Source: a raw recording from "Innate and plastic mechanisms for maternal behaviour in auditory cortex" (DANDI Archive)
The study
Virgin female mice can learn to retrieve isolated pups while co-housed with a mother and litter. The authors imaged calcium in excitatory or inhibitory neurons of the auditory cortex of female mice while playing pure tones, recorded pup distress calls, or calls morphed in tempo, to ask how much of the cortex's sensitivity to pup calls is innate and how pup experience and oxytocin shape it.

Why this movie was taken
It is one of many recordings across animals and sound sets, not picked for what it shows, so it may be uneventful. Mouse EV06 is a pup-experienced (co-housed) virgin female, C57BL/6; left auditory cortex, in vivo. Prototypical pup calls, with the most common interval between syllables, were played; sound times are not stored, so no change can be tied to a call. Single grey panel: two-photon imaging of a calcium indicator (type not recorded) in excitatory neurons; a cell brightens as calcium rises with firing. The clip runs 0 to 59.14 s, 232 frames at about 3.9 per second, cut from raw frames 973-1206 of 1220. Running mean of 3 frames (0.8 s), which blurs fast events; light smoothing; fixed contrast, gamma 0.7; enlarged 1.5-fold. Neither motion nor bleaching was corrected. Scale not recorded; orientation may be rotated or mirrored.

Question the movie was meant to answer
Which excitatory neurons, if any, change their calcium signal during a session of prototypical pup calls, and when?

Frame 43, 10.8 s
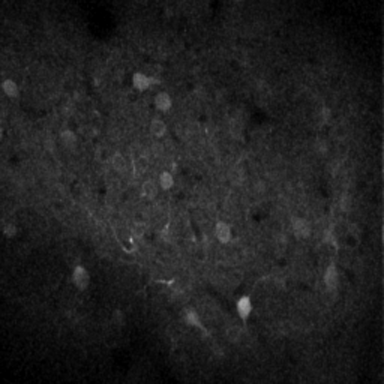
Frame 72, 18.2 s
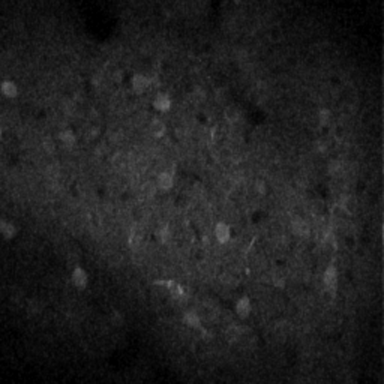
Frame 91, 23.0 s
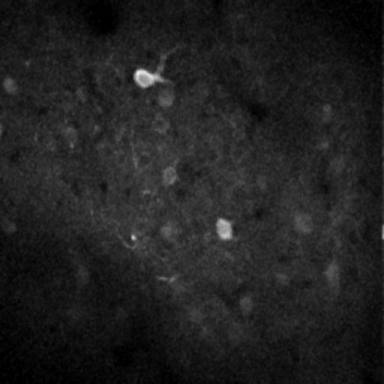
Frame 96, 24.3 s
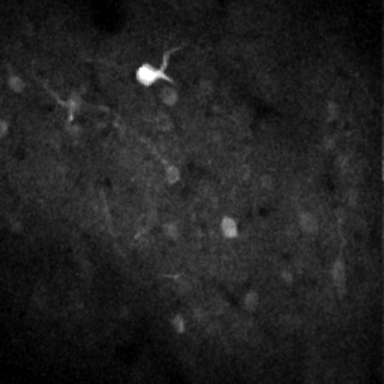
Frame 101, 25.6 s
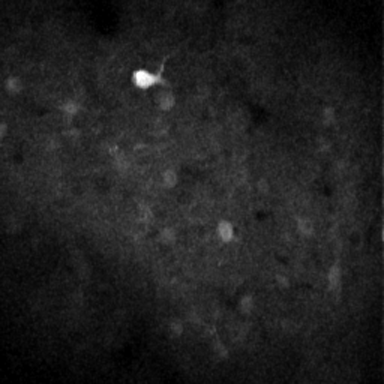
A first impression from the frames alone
The tapering neuron fires about every 10 s, perhaps showing the hidden rhythm of the sound trials. Noted half-rises fall at 7.7, 28.2, 38.1, 48.4 and 58.6 s. The last four are 9.9, 10.3 and 10.2 s apart, and the 20.5 s gap is about two such intervals. Its soma is also faintly visible at 18.2 and 18.4 s but hardly at 16.9 or 20.2 s, so the missing beat may be present but weak. At 0.0 s it is bright and then dims, as a burst about 2 s before the clip would leave it. The dark-zone neuron rises shortly earlier on three of these beats (6.9, 27.6, 37.6 s), but also off beat at 11.3 s. Inference: sounds at fixed intervals are the simplest cause, which would make this the best candidate for a call-driven cell in the clip. A slow internal or movement rhythm is the alternative. This is one cell picked from about ten, with few events, and the 18 s and 58.6 s events are weak.

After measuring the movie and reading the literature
One neuron keeps a ten-second recording clock
In a mouse hearing pup calls, one auditory-cortex neuron brightened on five of six beats about 10 seconds apart, and in two other recordings of that mouse it brightened on some beats of the same clock counted from the start of recording, so it is probably following the sound schedule, although the sound times themselves are not known.

What cannot be tested comes first. Sound times are not stored and the paper's Methods could not be opened, so no rise can be tied to a call and the cause is an inference. The claim concerns one cell in one mouse.

The first reader saw a neuron with a tapering dendrite light up about every ten seconds. That is real: five rises, 20.6, 9.8, 10.4 and 10.2 s apart, hit five of six beats. A faint rise on the skipped beat near 18 s falls below the event threshold, and one faint off-beat rise occurs at 41.8 s. Saturation and image motion do not explain them.

One regular cell chosen by eye proves little. Two other movies show the same field, and their captions give raw frame numbers. A schedule that starts with each recording should put rises at the same frame count, modulo 40. The main clip set the phase; both held-out movies agree, each at p = 0.0086, jointly 7e-5 or 0.00125 depending on the test. It survives removing the largest beat (0.026 and 0.013), and is marginal in one movie when ranks replace sizes (0.052). A blind search over the field and all phases lands on this soma and outlines its dendrite. None of seven other cells passes in both held-out movies, including the supposed companion in the dark zone.

The match is imperfect. At the usual threshold 9 of 11 events are on beat, 4 of 6 in the held-out movies, but only 9 of 18 beats are hit. The field has no shared rhythm, and other mice give at best a hint.

A free-running rhythm would not return to the same frame count in separate recordings, so an external, recording-locked event is the best explanation (about 88%), most likely the call (about 75%). Another trial-linked noise or an evoked movement would look the same. The running mean blurs timing by about a frame but cannot make a 40-frame period, and excerpting cannot align three clips cut at different places. Recording lengths fit 40-frame trials, noticed afterwards.

Biologically this is ordinary. Single auditory cells following a fixed sound schedule are in print (PMC11538960), as are sparse strong responders, and call responses are the study's subject. What remains is practical: the hidden trial clock can probably be read from this cell. The deciding check is the stimulus log against all 1220 frames.

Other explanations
Probabilities as the cause of the timing; the call itself has 75%.
- TRIAL-LOCKED CUE OTHER THAN THE CALL (relay or speaker noise), or body movement evoked by the trial: 13%. Image motion is not consistently raised at phases 0 to 4 in EV06, but small movements are not recorded.
- CHANCE, WITH SELECTION OF A REGULAR CELL: 7%. Selection weakens the main-clip test. The held-out tests and blind search speak against it, but they rest on few events (4 on beat, 2 off at z 5).
- SLOW INTERNAL RHYTHM: 4%. It explains spacing in one clip, but not a return to the same frame-count phase in separate recordings.
- OPTICAL, ACQUISITION OR PROCESSING ARTEFACT: 1%. The 3-frame running mean blurs rises by about a frame and cannot create a 40-frame period. Fixed contrast is constant within a clip. Excerpting cannot align three clips cut at different raw frames (973, 776, 135). A field-wide fault would not outline one soma and dendrite.
- DRIVE FROM THE DARK-ZONE CELL: it leads by 0.4 to 0.7 s on three beats but is not clocked elsewhere; not supported.

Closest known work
Nearest paper opened: PMC11538960 (passages). Two-photon imaging of layer 2/3 auditory cortex; single cells respond to ultrasonic syllables and tones on a fixed 5 s schedule, 10 repeats, with a responsiveness test taken from Schiavo et al. 2020. Same: single cells following a fixed sound schedule. Differs: young mice, adult male calls, known sound times. What is left as new is only methodological: a recording-locked period of about 40 frames recovered from images without sound times.
- PMC7677212 (source paper, not openable; record abstract read): same dataset; call-evoked excitatory responses.
- PMC7459331 (opened, passages): about 5 to 7% of layer 2/3 auditory cells respond strongly to a learned sound. Same: one strong cell among weak ones. Differs: reward training, reliable responses; this cell misses half its beats.
- PMC5830453 (opened, passages): pup-call-tagged neurons respond alike to different pup calls. Differs: spikes, anaesthesia, tagging.
- PMC8387235 (opened, passages): pup-call responses rise in left auditory cortex of co-housed virgins; no comparable single-cell imaging in those passages.
- PMC13321355 (opened, passages): brain-wide pup-call responses; no test of this.

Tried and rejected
- Field-wide 40-frame rhythm from all detected onsets: absent in main (p 0.90), 471 (0.45) and 468 (0.18). Nominal hits at 40 frames in EV42 (0.03) and NV21 (0.002) used a null that treats cells as independent, and their mean phases (24 and 29) do not match phase 3, so they are not counted.
- Neuropil autocorrelation at 40 frames in EV06: -0.02, 0.04, -0.24, no rhythm.
- 20-frame (5.1 s) clock: coherence 0.60 against 0.76 near 40 frames; a harmonic suffices.
- Dark-zone neuron as clocked partner: rejected.
- Other cells at phase 3: 0 of 7 pass in any of three movies. Faint processes at the right edge peak at phases 2 to 3, and pixels over threshold outside the cell peak at phase 3 (P = 0.03); suggestive only.
- Central cell at phase 21 to 25: p 0.03 in 468, 0.66 in 471; not supported after seven cells tested twice.
- Regular choice among three calls by trial: too few trials.
- A different alignment of the three movies, off by one frame, scores slightly higher (5.49 against 5.46); this is the same peak within index error.

